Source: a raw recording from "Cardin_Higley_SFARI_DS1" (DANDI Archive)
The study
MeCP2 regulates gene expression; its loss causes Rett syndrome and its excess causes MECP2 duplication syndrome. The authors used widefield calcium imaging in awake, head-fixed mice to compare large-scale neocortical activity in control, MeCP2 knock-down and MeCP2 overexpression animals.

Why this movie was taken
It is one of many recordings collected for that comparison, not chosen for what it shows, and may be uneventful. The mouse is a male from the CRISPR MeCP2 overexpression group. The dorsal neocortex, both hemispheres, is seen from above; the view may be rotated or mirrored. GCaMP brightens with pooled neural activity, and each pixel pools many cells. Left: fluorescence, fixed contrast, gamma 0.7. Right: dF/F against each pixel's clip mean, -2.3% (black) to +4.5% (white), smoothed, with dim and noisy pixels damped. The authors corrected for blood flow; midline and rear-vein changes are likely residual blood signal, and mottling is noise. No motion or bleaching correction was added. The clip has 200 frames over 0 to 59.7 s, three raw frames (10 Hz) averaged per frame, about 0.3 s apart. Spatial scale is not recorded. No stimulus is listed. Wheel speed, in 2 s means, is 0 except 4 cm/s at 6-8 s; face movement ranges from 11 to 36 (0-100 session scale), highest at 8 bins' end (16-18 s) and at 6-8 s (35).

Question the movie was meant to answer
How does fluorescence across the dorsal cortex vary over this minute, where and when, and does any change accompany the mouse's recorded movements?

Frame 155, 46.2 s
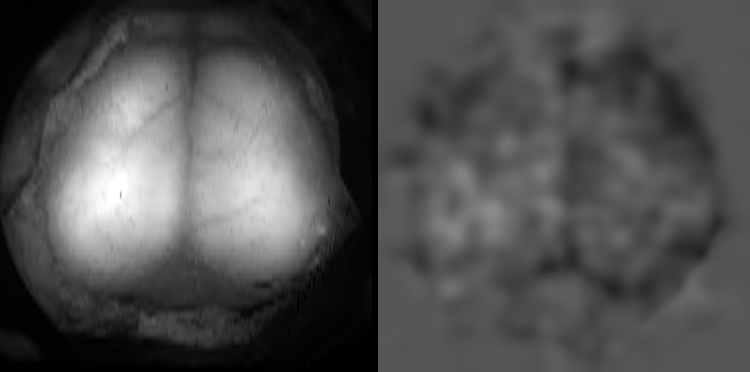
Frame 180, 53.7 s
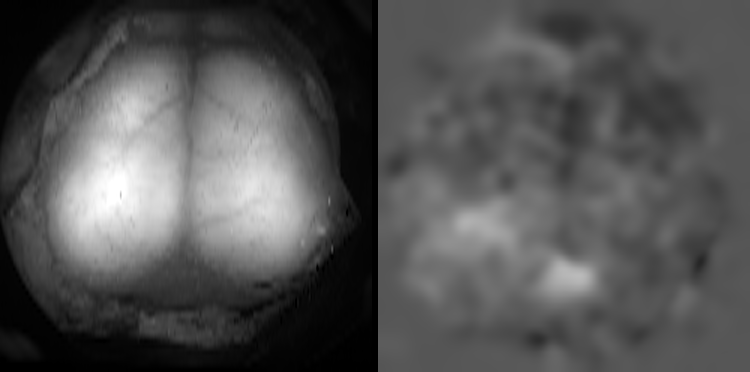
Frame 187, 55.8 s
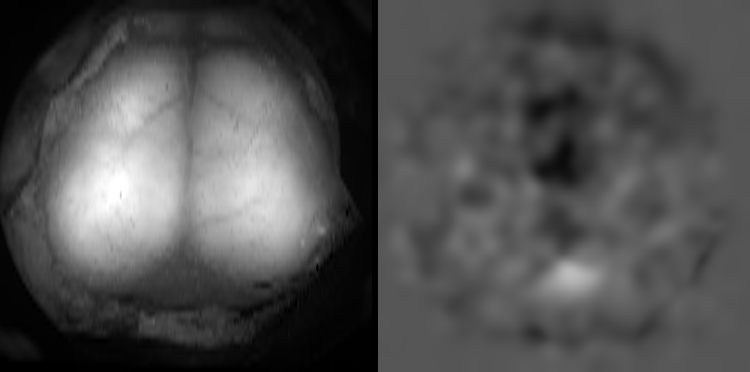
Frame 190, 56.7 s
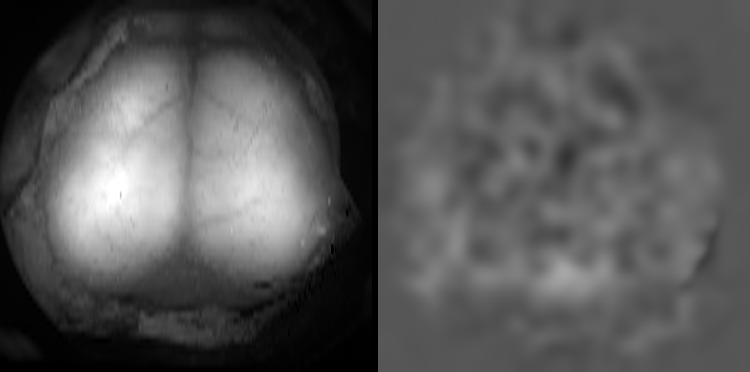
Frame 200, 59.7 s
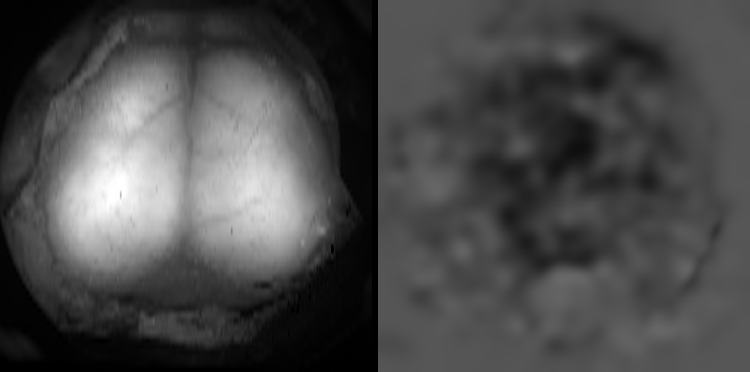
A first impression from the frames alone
A local burst in posterolateral cortex stays on one side. Seen: a compact area rises at 53.7 s, peaks at 54.0 s at roughly 2-3% and fades at 54.3 s, while the mirror area in the other hemisphere stays near the clip mean. Established: callosal coupling and shared arousal usually make spontaneous dorsal cortical activity largely bilateral, and one-sided sensory input or local recurrent activity can break that symmetry. Inference: this may be a visual-area or posterior somatosensory event that escaped callosal spread. Face movement is low in its bin, and the rear-midline flash weakens as the patch peaks, so the movement and venous explanations that trouble the bilateral rises fit it less well.

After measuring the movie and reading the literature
A brief one-sided flash in rear-side cortex
In one resting mouse whose two brain halves usually brighten together, one rear-outer patch of cortex brightened almost alone for about a second, once in 15 brightenings; the cause is not known.

The decisive tests cannot be run here: the calcium-insensitive channel, an atlas or sensory map, eye and whisker video, the 10 Hz trace and the full session are unavailable. What follows is one event in one minute from one mouse.

For most of this minute the two halves of the cortex act together. The posterolateral patch and its mirror correlate at r=0.87, and 14 of 15 rises of the patch above 1.5% were shared, as were all 12 rises of the mirror. The exception is 53.7-54.3 s. The patch reaches 2.63% while the mirror reaches 0.42%, and these three frames are the three largest left-right differences of 200. A search over all places and frames puts it first, z about 7-8 against 5-6.

The event appears in the fluorescence panel too, in interleaved rows separately and without image movement. It is not perfectly isolated: both hemispheres rise faintly, by 0.6-0.9% around the mirror point, and the rear-midline signal flashes in the same frames. That coincidence speaks for a vascular share, but 13 of 14 other such flashes brought no comparable asymmetry, and about 0.9 s is short for blood flow. I judge it neural at about 85%.

The site is inferred. It lies rear and lateral, beside a bilateral posterior band seen outside the event, which suggests visual cortex; but it peaks at the band's front edge and extends forward and medially, so barrel or parietal cortex remains a real rival. Low face movement averaged over two seconds cannot exclude a whisker flick or a saccade. That the burst 'escaped callosal spread' is a mechanism that was not tested.

It did not recur at that place in the same mouse's other session. By one fixed rule, one-sided events appeared in 1 of 4 other testable movies, and that one came during running with motion-like structure; two that looked convincing by eye, in mice 403 and 112, failed the rule. The control's left hemisphere is too dim to use. Nothing here concerns MeCP2.

No source paper was found. The nearest work opened, PMC6510533, shows ongoing activity that is largely bilateral, least so in monocular V1, with unilateral visual responses on top. A rare one-sided posterior event fits that picture. What is left is a single example, not a new phenomenon. I confirm the observation, partly support the interpretation and score it low.

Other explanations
(1) Posterior barrel or parietal event from a whisker twitch or touch. For: front-edge peak, forward-medial extension. Against: face movement low at 16, but a 2 s whole-face mean cannot exclude one twitch. About 30% as the site. (2) One-sided retinal input (light, saccade) as the trigger of a visual event: fits site and duration, no eye or light record; not separable from spontaneous activity. (3) Blood-flow residue, about 8%. For: the rear-midline flash coincides. Against: 13 of 14 such flashes bring no comparable asymmetry and r=0.00; about 0.9 s is short for it. The decisive channel is missing. (4) Motion, lighting or window-edge artefact, about 3%: shift at most 0.04 px, edge line on the other side. (5) Noise or slow left-right drift, about 2%: a drift exists (about -1 to +0.5% over the clip) but 1.94% remains after removing it, MAD 0.36%. (6) MeCP2 overexpression: cannot be tested, one event and no usable control.

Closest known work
Nearest: PMC6510533 (opened, passages read): awake mouse widefield voltage and GCaMP imaging; ongoing activity is largely bilateral, strongest near the midline, less so in monocular V1; it separates symmetric and asymmetric parts, and unilateral stimuli give unilateral visual responses on top. Same: signal, preparation, plausible site, left-right comparison. Differs: mapped areas, statistics over sessions, no MeCP2 change; passages read do not single out individual unstimulated one-sided bursts. Left as new: only a single worked example, in a MeCP2 overexpression mouse. PMC5401891 (opened, searched passages): voltage waves during recovery from anaesthesia, only those covering at least 50% of cortex, so this event would be left out. PMC5550430 (abstract only): drug-induced focal seizures and interictal events in V1, spreading homotopically and orders of magnitude larger than visual responses; this patch is smaller than the same patch's bilateral flash (3.80% at frame 188), so it does not look epileptic.

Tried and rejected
Motion: at most 0.04 px. Display scaling: left panel agrees. Row interpolation: interleaved rows agree. Wrong mirror axis or offset mirror response: three axes agree, no offset peak. Coupling to the rear-midline flash: 13 of 14 flashes lack it. Recurrence of the same pattern: next-best template frames 170 and 156 score 0.51 and 0.48 against 1.23, within the opposite-sign range (-0.59); other session best 0.45 against -0.61. My own claim of clear focal one-sided events in mice 403 and 112: by eye only, failed the fixed rule, withdrawn. Control comparison: failed, left hemisphere too dim. Projection, averaging, excerpting: each pixel already pools depth and many cells, so the event's cells and layer are unknown; averaging three raw frames and skipping lines blurs onset and could hide a short lead or lag, but cannot put a peak on one side over 3 frames and in interleaved rows; the clip-mean baseline shifts levels, and the running-median version still shows it. The clip is 600 of 30360 raw frames, so the rate is unknown. The authors' blood correction was applied before I saw the data and an error in it cannot be checked.

